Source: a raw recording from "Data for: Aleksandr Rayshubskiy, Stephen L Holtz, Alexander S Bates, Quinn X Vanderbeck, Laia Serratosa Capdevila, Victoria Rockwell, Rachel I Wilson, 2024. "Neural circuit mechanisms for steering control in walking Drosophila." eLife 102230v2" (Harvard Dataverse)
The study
The paper concerns neural circuits for steering in walking Drosophila. This part of the deposit holds 177 two-photon volumetric trials of the central complex, from four experimental and four control flies. Pump puffs (presumably ATP) were apparently meant to activate P-EN1 neurons through the ATP-gated channel P2X2 while E-PG compass neurons were imaged; controls apparently lack the P-EN1 driver. This is inferred from file and folder names.

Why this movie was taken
It is one trial of that collection, experimental fly 19, trial 7, in a living fly inferred to be tethered on a ball. Top: green, channel 1 (inferred GCaMP6f in E-PG neurons, brighter when calcium rises); magenta, red detector, source unknown. Bottom: green dF/F of the same field, black-red-yellow-white for 0 to 2.5, relative to each pixel's 20th percentile. Inferred puffs at 5.6, 22.5, 35.1, 43.1 and 59.3 s; substance, dose and site not recorded. 250 frames, 0.242 s each, 0 to 60.5 s. Each frame averages 3 volumes of 16 planes, so depths overlap; smoothed, no motion correction, so brain movement can alter dF/F. Neuropil not named, scale and orientation unknown, walking not shown.

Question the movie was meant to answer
Does the E-PG calcium signal change in level or position over the trial, and is any change related in time to the puffs?

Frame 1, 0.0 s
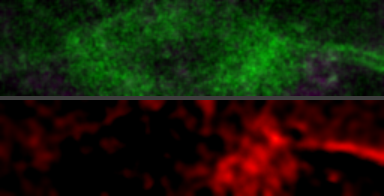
E-PG neurons, the fly's compass cells, link the ellipsoid body, the protocerebral bridge and the gall. In other work, their mutual excitation through partner cells, together with broad inhibition, sustains a single bump of activity that tracks heading. P-EN1 neurons receive E-PG input in the bridge and project back to the ellipsoid body with an offset, so stronger P-EN1 drive on one side pushes the bump around as the fly turns. If the inferred design is right, ATP puffs will open P2X2 channels in P-EN1 cells, and the E-PG calcium signal will show whether the compass is displaced, strengthened or disrupted.

Before the first puff, the E-PG population is already unevenly active. GCaMP outlines what is probably the ellipsoid body, a broad arch around a dimmer centre, and dF/F is raised on one flank while the opposite flank stays near its baseline. That fits a standing bump, so the compass probably holds a heading without stimulation. A thin process leaving the active flank is also elevated, probably an E-PG neurite bundle carrying the same activity, although brain movement across so narrow a structure could mimic a rise. One frame cannot show whether the bump is stable, and the fly's heading is unknown.

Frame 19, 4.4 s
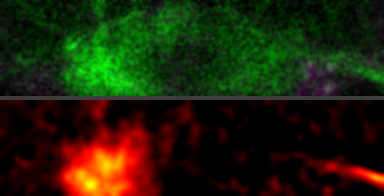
The E-PG bump is moving and changing strength on its own, since all of this precedes the first puff at 5.6 s. Activity first wavers between a weak focus on the original flank and a diffuse rise across both flanks. By 2.9 s it strengthens along the top of the arch and that flank. It then weakens and spreads as a new focus appears low on the opposite side, and by 4.4 s that flank holds one compact, much stronger bump while the first is near baseline. Raw GCaMP shifts the same way, so brain movement alone is unlikely to explain the swap.

Recurrent excitation with broad inhibition would favour one winner. A turn, carried by natural P-EN drive, could have moved the bump, but walking is not shown and a jump is possible. The bump seen at the start was therefore not stable. The thin process looks bright after its neighbouring flank falls silent, but at 4.4 s the whole brain has dropped by about a tenth of the ring's visible height, which carries the process onto normally dim tissue. That rise is therefore mostly movement, not calcium.

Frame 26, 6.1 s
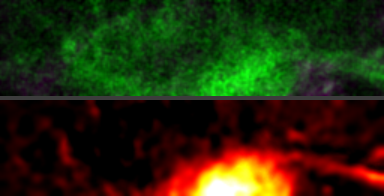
The E-PG bump swings back across the ring, and the move appears to start just before the first puff. Activity stays compact on its flank until 4.9 s. By 5.3 s it has weakened and slid toward the midline along the lower edge, and at 5.6 s it is a weak band reaching both sides. The opposite flank then takes over by 5.8 s and intensifies by 6.1 s beyond the earlier bump, reaching the top of the dF/F scale, while the original flank falls to near baseline. Raw GCaMP shows the same exchange, so this is probably real calcium redistribution.

The path looks more like a fast sweep through neighbouring E-PG wedges than a clean jump, though the lower ring may lie partly outside the field. A turn could have begun it. The surge after 5.6 s suits P-EN1 activation feeding the ring, but similar relocation occurred without a puff, so causation is unproven; any smoothing across time would also blur the onset.

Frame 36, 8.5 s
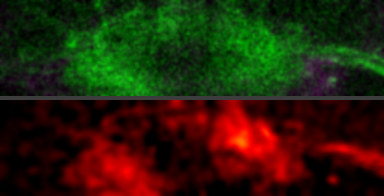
The E-PG bump keeps travelling round the ring in the same rotational sense as its earlier sweep, then begins to share the ring. It stays compact and near the top of the dF/F scale low on its flank through 6.8 s, climbs that flank from 7.3 s, and by 8.0 s is weaker and stretched along the top of the arch. By 8.5 s the upper flank still holds the stronger focus, at about half its 8.0 s level, while a second, weaker focus rises low on the opposite flank.

The climb through adjoining wedges suits P-EN neurons exciting E-PG neighbours in one direction, from a turn or the puff. The pause of about a second before it argues against a simple steady push; it could reflect a bump held in place while the puff's drive lasts. The final weak pair suggests a handover between sites, with inhibition briefly favouring neither; calcium decay and volume averaging could make a fast jump look like two bumps. The fine loop beside the flank at 6.6–6.8 s brightens with the bump while the brain is back near its usual position, so it probably consists of E-PG neurites carrying the same calcium.

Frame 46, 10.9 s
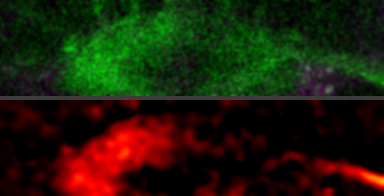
The E-PG bump returns to the opposite flank and then switches sides within two seconds, more than three seconds after the puff and with no new one recorded. At 8.7 s weak activity bridges the arch between the flanks, and by 9.0 s the process-side flank is near baseline and the opposite flank leads. The bump has therefore probably carried on over the arch, completing about one lap since 4.9 s, although the focus already low on that flank at 8.5 s allows a handover. It weakens, then strengthens into a compact bump at 9.7 s. By 10.2 s the process-side flank leads again, lower than before; at 10.4 s both are weak, and by 10.9 s the opposite flank holds a broad bump reaching toward the top of the arch.

Raw GCaMP follows these exchanges, so inhibition is probably still selecting one winner. Fast turns or an unstable bump could explain them, and the direction of travel after 9.0 s is unclear. Similar shifts before the puff weaken any specific link to P-EN1 activation. The thin process is brighter at 10.9 s, but the brain has dropped at that moment, so movement is the likely cause.

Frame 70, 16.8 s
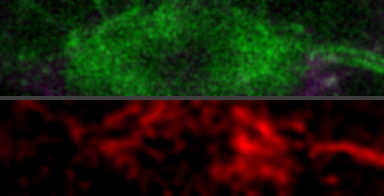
The E-PG bump makes one more excursion to the process-side flank, settles for about two seconds, then travels over the arch. At 11.9 s activity joins both flanks along the lower edge and peaks low on the process side; by 12.9 s the opposite flank has won with a compact, strong bump. It stays there at nearly constant strength until 14.6 s, drops by about half at 14.8 s, and climbs the flank from 15.1 s. It reaches the top of the arch by 15.8 s and by 16.8 s is a weak, broad patch on the process-side flank.

That hold shows the ring can still maintain a position, probably through recurrent excitation and inhibition. The later path runs in the opposite rotational sense to the 4.9–8.0 s sweep, as a reversed turn carried by natural P-EN drive could produce. It occurs 9–11 s after the puff, so a direct P-EN1 effect is unlikely. The brain is displaced for most of the hold, but the bump keeps its place on the ring once that shift is allowed for. At 16.8 s streaky edges appear in dF/F, so movement probably contributes to the weak pattern, although raw GCaMP supports the switch of flank.

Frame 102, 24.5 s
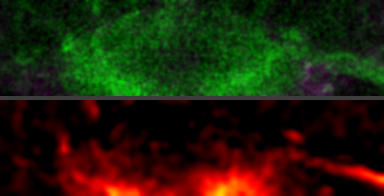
The E-PG ring moves its bump between flanks at low strength, settles on the opposite flank before the second puff, then produces a very strong focus low on the process side just after it. The weak process-side patch of 16.8 s gives way to an equally weak one on the opposite flank at 17.0–17.5 s. By 18.0 s the process-side flank holds a compact, strong bump. It fades within a second, both flanks are weak at 18.7 and 19.7 s, and it recovers to moderate strength at 20.2–20.7 s, so this is an intermittent hold. By 21.9 s the opposite flank has won. After the puff at 22.5 s activity runs along the lower ring, and from 23.1 to 24.1 s the low process side is at the top of the dF/F scale; by 24.5 s two weaker foci flank the midline.

The first puff was also followed by a swing from the opposite flank to a strong low process-side bump held for about a second, and this surge nearly matches that one. The repetition favours P-EN1 drive, though spontaneous swaps remain common. The brain is displaced from 22.4 s, before and during the surge, so dF/F may be distorted, but raw GCaMP rises strongly and the surge remains once the shift is allowed for. The final pair could be a handover or one broad bump partly outside the field.

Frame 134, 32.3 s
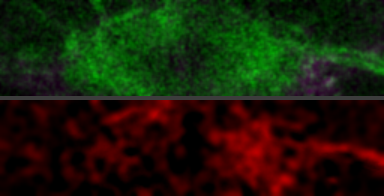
The E-PG bump keeps changing sides with no new puff, but after 26 s each winner is weaker. The pair at 24.5 s resolves into one strong bump on the flank away from the process, which peaks at 25.3 s; this favours a handover, with inhibition then suppressing the loser. By 26.2 s both flanks hold weak foci, at 26.7 s activity runs up that flank to the arch top, and by 27.7 s it is faint and diffuse. A weak patch leads on the process side at 28.4 s, passes over the top of the arch at 28.9–29.2 s, and reaches the opposite flank as a moderate bump at 29.6 s. That fades by 31.1 s, and after a moderate process-side bump at 31.6 s, that flank still leads with a broad, low patch at 32.3 s. Raw GCaMP follows these exchanges.

The arch crossing has the rotational sense of the 4.9–8.0 s sweep, so a slow, weak bump can still travel through neighbouring wedges. The decline could mean that a puff-evoked boost is wearing off, or that the fly is turning less, since E-PG bump amplitude varies with angular velocity in other work (PMC5440168). Similar weak phases preceded the second puff, so neither is established. The process brightens at about 29.5 s as the brain briefly drops, so that rise is probably movement.

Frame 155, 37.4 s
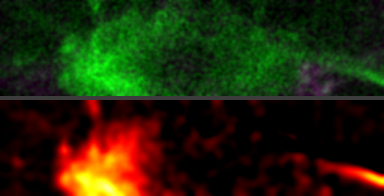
The E-PG ring goes from its weak state to one of its strongest bumps right after the third puff, at 35.1 s. Beforehand, a moderate process-side bump at 33.0 s gives way to low activity on both flanks, and by 35.0 s only a faint patch lies low on the process side. By 35.7 s that site approaches the top of the dF/F scale and at 36.0–36.2 s exceeds it, while the opposite flank is near baseline.

Three puffs have now been followed by strong activity low on this flank, which makes spontaneous coincidence unlikely. In other work, activating P-EN neurons reliably raises E-PG calcium (PMC5440168); here it may have amplified a patch already there. The brain stays nearly still until 36.4 s and raw GCaMP rises too, so this surge is not a movement effect, and the loop beside the flank probably shares its calcium.

The bump then leaves along the lower ring: at 36.7 s two foci straddle the midline, at 36.9 s the one away from the process dominates, and by 37.4 s that flank holds a strong bump while the puff-associated site is silent. This path has the opposite sense to the 4.9–8.0 s sweep. The ring therefore keeps its competition while still strongly active.

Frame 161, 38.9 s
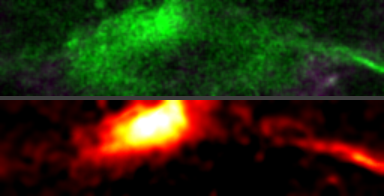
The E-PG bump holds for about a second, then advances to the top of the arch as one of the strongest bumps in the trial. It stays compact on the flank away from the process through 38.1 s and loses a little strength at 38.4 s. At 38.6 s it is a weaker band reaching up that flank, and by 38.9 s activity at the arch top exceeds the dF/F scale while the lower flank is nearly silent. Raw GCaMP brightens there while the brain barely moves, so this is real calcium redistribution.

The band suggests a fast step through neighbouring wedges, as asymmetric P-EN drive during a turn could produce. The bump reached this flank along the lower ring, so it has kept one rotational sense since the puff, opposite to the 4.9–8.0 s sweep. The surge comes 3.8 s after the puff, so very strong E-PG activity does not require immediate stimulation; lingering ATP or vigorous turning are possible but untested.

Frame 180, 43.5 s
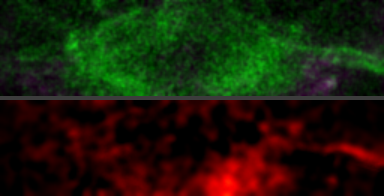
The E-PG bump stays on one side of the ring for about four seconds, rocking back and forth, then leaves around the fourth puff at 43.1 s. From the arch top it slips down the flank away from the process by 39.6 s, weaker, returns upward and strengthens by 41.3 s, then descends and shrinks by 42.8 s while the opposite flank stays near baseline. Small alternating turns carried by natural P-EN drive could rock it this way, while recurrent excitation and inhibition keep it a single bump.

By 43.5 s that flank is nearly silent and a modest focus occupies the lower ring on the process side, with raw GCaMP brighter there. This is the fourth puff followed by activity in that region, which strengthens the case for a P-EN1 effect. However, the bump was already descending, so a turn could have carried it along the lower ring, as at 4.9–6.1 s. So far there is relocation without the earlier surge. The brain stays almost still from 42.5 to 43.5 s, so movement does not explain the change of site.

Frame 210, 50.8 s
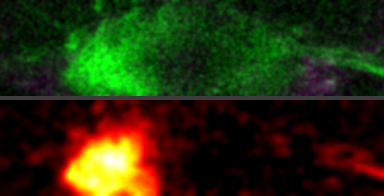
The E-PG ring answers the fourth puff with a full surge low on the process side, then alternates between flanks and ends with one of its largest bumps, 7.7 s after that puff. The modest focus of 43.5 s grows until it exceeds the dF/F scale at 44.0–44.2 s, with the opposite flank near baseline and raw GCaMP bright. So this puff, like the first three, is followed within about a second by a very strong bump at the same place. At 44.7 s activity has crossed along the lower ring and is strongest away from the process, though the brain is displaced then. It returns at once, and at 45.2–45.7 s the process-side flank again reaches the top of the scale, this time higher up.

Both flanks are weak at 47.1 s, and the opposite flank leads faintly at 47.6–47.9 s before the process side recovers at 48.4 s, so the bump probably left and came back. It is weaker at 49.1 s, recovers at 49.6 s, and by 50.8 s the opposite flank has won, with raw GCaMP rising strongly there and the loser near baseline.

Inhibition is probably still enforcing one winner. P-EN1 drive fits the first surge best; the later strength points to turning, walking or intrinsic instability. The final route across is unresolved.

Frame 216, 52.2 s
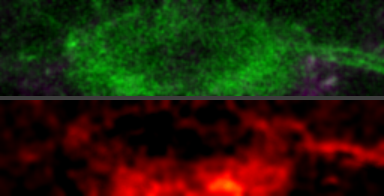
The E-PG bump crosses the lower ring from one flank toward the other, and its route can be followed frame by frame. It stays compact and very strong on the flank away from the process through 51.3 s, then within one frame weakens and stretches down toward the midline. By 51.8 s the upper part of that flank is nearly silent and two foci straddle the midline, joined by weaker activity; by 52.2 s the lead has passed to the process side. Raw GCaMP shows the same shift.

This is the rotational sense of the 4.9–6.1 s sweep, as a turn carried by natural P-EN drive could produce. It occurs over 8 s after the fourth puff, so the path seen around some puffs does not need one. The bump is only moderate as it arrives, unlike the saturating activity that has followed each puff so far. The pair of foci probably reflects a bump in transit, partly below the field, which could also exaggerate its weakening; a handover between two sites is still possible. The brain hardly moves during the crossing, so the transfer is a real change in calcium.

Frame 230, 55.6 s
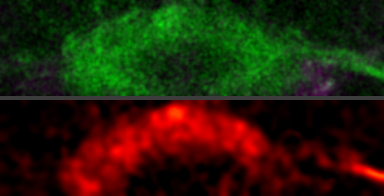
The E-PG bump completes its crossing, falters and recovers, then spreads up and over the arch. By 52.7 s the process-side flank holds a strong bump and the opposite flank is silent, supporting my reading of the earlier pair as a bump in transit. At 53.5 s only weak foci straddle the midline, and at 53.7 s the lower part of the opposite flank leads weakly, so the bump probably slipped back as it lost strength. The process-side flank regains it by 53.9 s and by 54.4 s holds a compact, strong bump higher up, which weakens and extends toward the arch top at 55.2 s.

By 55.6 s moderate activity spans the arch down to the opposite flank, while the lower process side is nearly quiet. This continues the same rotational sense, as sustained turning through natural P-EN drive could produce. Fast travel blurred by averaging and slow calcium decay could broaden the bump, as could weakened inhibition. The brain dips at 54.9–55.3 s, but the advance over the arch remains once that shift is allowed for. No puff occurred for over 12 s, so rapid rotation and strong bumps need no immediate stimulation.

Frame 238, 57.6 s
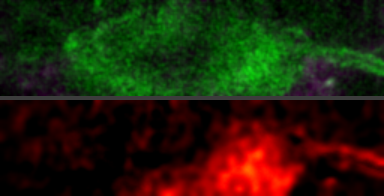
The E-PG bump completes roughly a full lap of the ring, the clearest sustained rotation so far. The broad activity of 55.6 s condenses into a very strong bump at the arch top by 55.9 s. It spreads down the flank away from the process by 56.4 s, then settles lower there and weakens at 56.6 s. At 56.9 s only a faint patch remains, at 57.1 s a small focus lies at the bottom of that flank, and by 57.3 s the lead has passed to the lower process side, with a weak band along the lower ring. By 57.6 s that flank holds a moderate bump and the opposite one is near baseline, with raw GCaMP agreeing.

The rapid narrowing favours a bump in motion over lost inhibition at 55.6 s. A lap of about three seconds since 54.4 s, roughly 110 degrees per second, would suit a sustained turn carried by natural P-EN drive, though walking is unseen. The brain is almost still from 55.9 s, so the path is not a movement effect. The last crossing is only faintly visible, and the dimming at 56.9 s could reflect passage below the field or a jump. This rotation is the background against which any puff response has to be judged.

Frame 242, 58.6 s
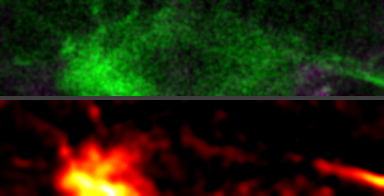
The E-PG bump abandons its rotation and swaps flanks before the fifth puff. The process-side bump fades in place by 57.8 s, and by 58.1 s only a faint trace remains low on that flank. One frame later, strong activity appears low on the opposite flank. By 58.6 s it has strengthened further and reaches the top of the dF/F scale, while the old site is near baseline.

The swap could be a reversed route along the lower ring, as a fast counter-turn through natural P-EN drive could produce. The arch shows no comparable wave, but a jump, with inhibition briefly favouring no site, fits too. The brain drops by about a tenth of the ring's visible height in the same frame that the bump appears, so its low first position and the bright process are partly movement. Allowing for that, the bump mainly grows on this flank. Raw GCaMP brightens clearly, so the surge is largely calcium.

This surge starts about 1 s before the inferred puff, so strong bumps as such are not specific to puffs. It lies on the flank opposite the place where activity has peaked after each earlier puff, so it does not weaken the link between puffs and that place.

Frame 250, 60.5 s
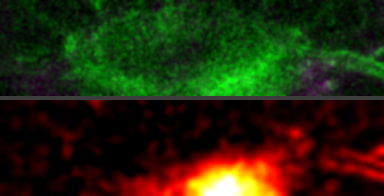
The E-PG bump reverses and crosses the lower ring just after the fifth puff, at 59.3 s. Up to the moment of the puff it extends up the flank away from the process and strengthens. By 59.8 s, the next frame, it is weaker and spreading downward. At 60.0 s two foci straddle the midline, at 60.3 s the process side leads, and by 60.5 s one very strong bump sits low there while the old flank is near baseline. Raw GCaMP shows the same transfer, and it remains once the shift of the brain is allowed for.

All five puffs have now been followed, within about a second, by E-PG activity that reaches the top of the dF/F scale low on the process side. Without a puff just before, that happened only at 45.2–45.7 s, about two seconds after the fourth. The same endpoint was reached from a bump on the opposite flank and from a ring that was almost quiet. P-EN1 neurons driven at a fixed site would pull the bump to one place, since P-EN activation excites E-PG cells in other work (PMC5440168). Similar but weaker crossings without puffs, and the first swing's early start, leave heading data necessary, yet a puff-evoked relocation is now the best reading.

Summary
E-PG neurons form the fly's compass. In other work, recurrent excitation and broad inhibition keep one bump of activity on their ring, and P-EN neurons shift it as the fly turns. Here GCaMP outlines a ring, probably the ellipsoid body, usually with one dominant flank. The bump was already weak and mobile before any puff, changing flanks by 4.4 s. It swept across the lower ring, up the process-side flank and probably over the arch at 4.9–9.0 s, swapped sides to 12.9 s, then held until 14.6 s before crossing the arch. After the second puff it surged low on the process side (23.1–24.1 s). Activity was weaker at 27–35 s, then surged at that site after the third puff. The bump rocked on one flank at 39–43 s, surged low on the process side again at 44.0–44.2 s after the fourth puff, crossed the lower ring at 51.3–52.7 s, and made roughly one lap at 54.4–57.6 s. By 60.5 s, after the fifth puff, a very strong bump sat low on the process side once more. Ring competition survived throughout, while position and strength kept changing.

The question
E-PG calcium clearly changes in level and position: the dominant flank differs at 0.0, 10.9, 37.4 and 60.5 s, with raw GCaMP agreeing. The change is also related in time to the puffs. All five were followed within about a second by activity at the top of the dF/F scale low on the process side (6.1, 23.1, 36.0, 44.0 and 60.5 s). Peak dF/F there averaged about 2.0 after puffs against 0.8 at random times, and only 1–2% of time-shifted puff trains matched it. The brain often shifted near puffs, but it stayed nearly still around the third, and the result survives correction for movement. One trial from another experimental fly showed a surge at a fixed site after all four puffs; single trials from two control flies, with 15 puffs, showed none. This supports a P-EN1-dependent relocation. Limits remain: the first swing began just before its puff, a weak patch preceded the third, the bump was descending before the fourth, comparable activity occurred at 45.2–45.7 s without a new puff, and heading is not shown.

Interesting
1. The bump made roughly a full lap in about three seconds, over 11 s after a puff. A sustained turn through natural P-EN drive could explain this, as could internal drift. I am fairly confident of the rotation, not its cause. Align bump phase with ball rotation, then silence P-EN neurons.

2. Bump strength and position varied separately: a nearly constant bump held from 12.9 to 14.6 s, whereas at 25–32 s the bump shrank while still changing sides. Turning speed, arousal or changing inhibition might set gain separately from heading; E-PG bump amplitude varies with angular velocity in other work (PMC5440168). Confidence is moderate, because depth averaging alters dF/F. Regress amplitude on walking with motion-corrected volumes.

3. The puffs set a common arrival point but not a common departure. The bump stayed low on the process side for up to about a second, then climbed that flank after the first puff but crossed the lower ring to the other flank after the second, third and, briefly, the fourth. The ring may return toward the heading set by turning or landmarks once P-EN1 drive fades. Confidence is moderate in the routes and low in the cause. Compare departure direction with ball rotation and pre-puff bump position.

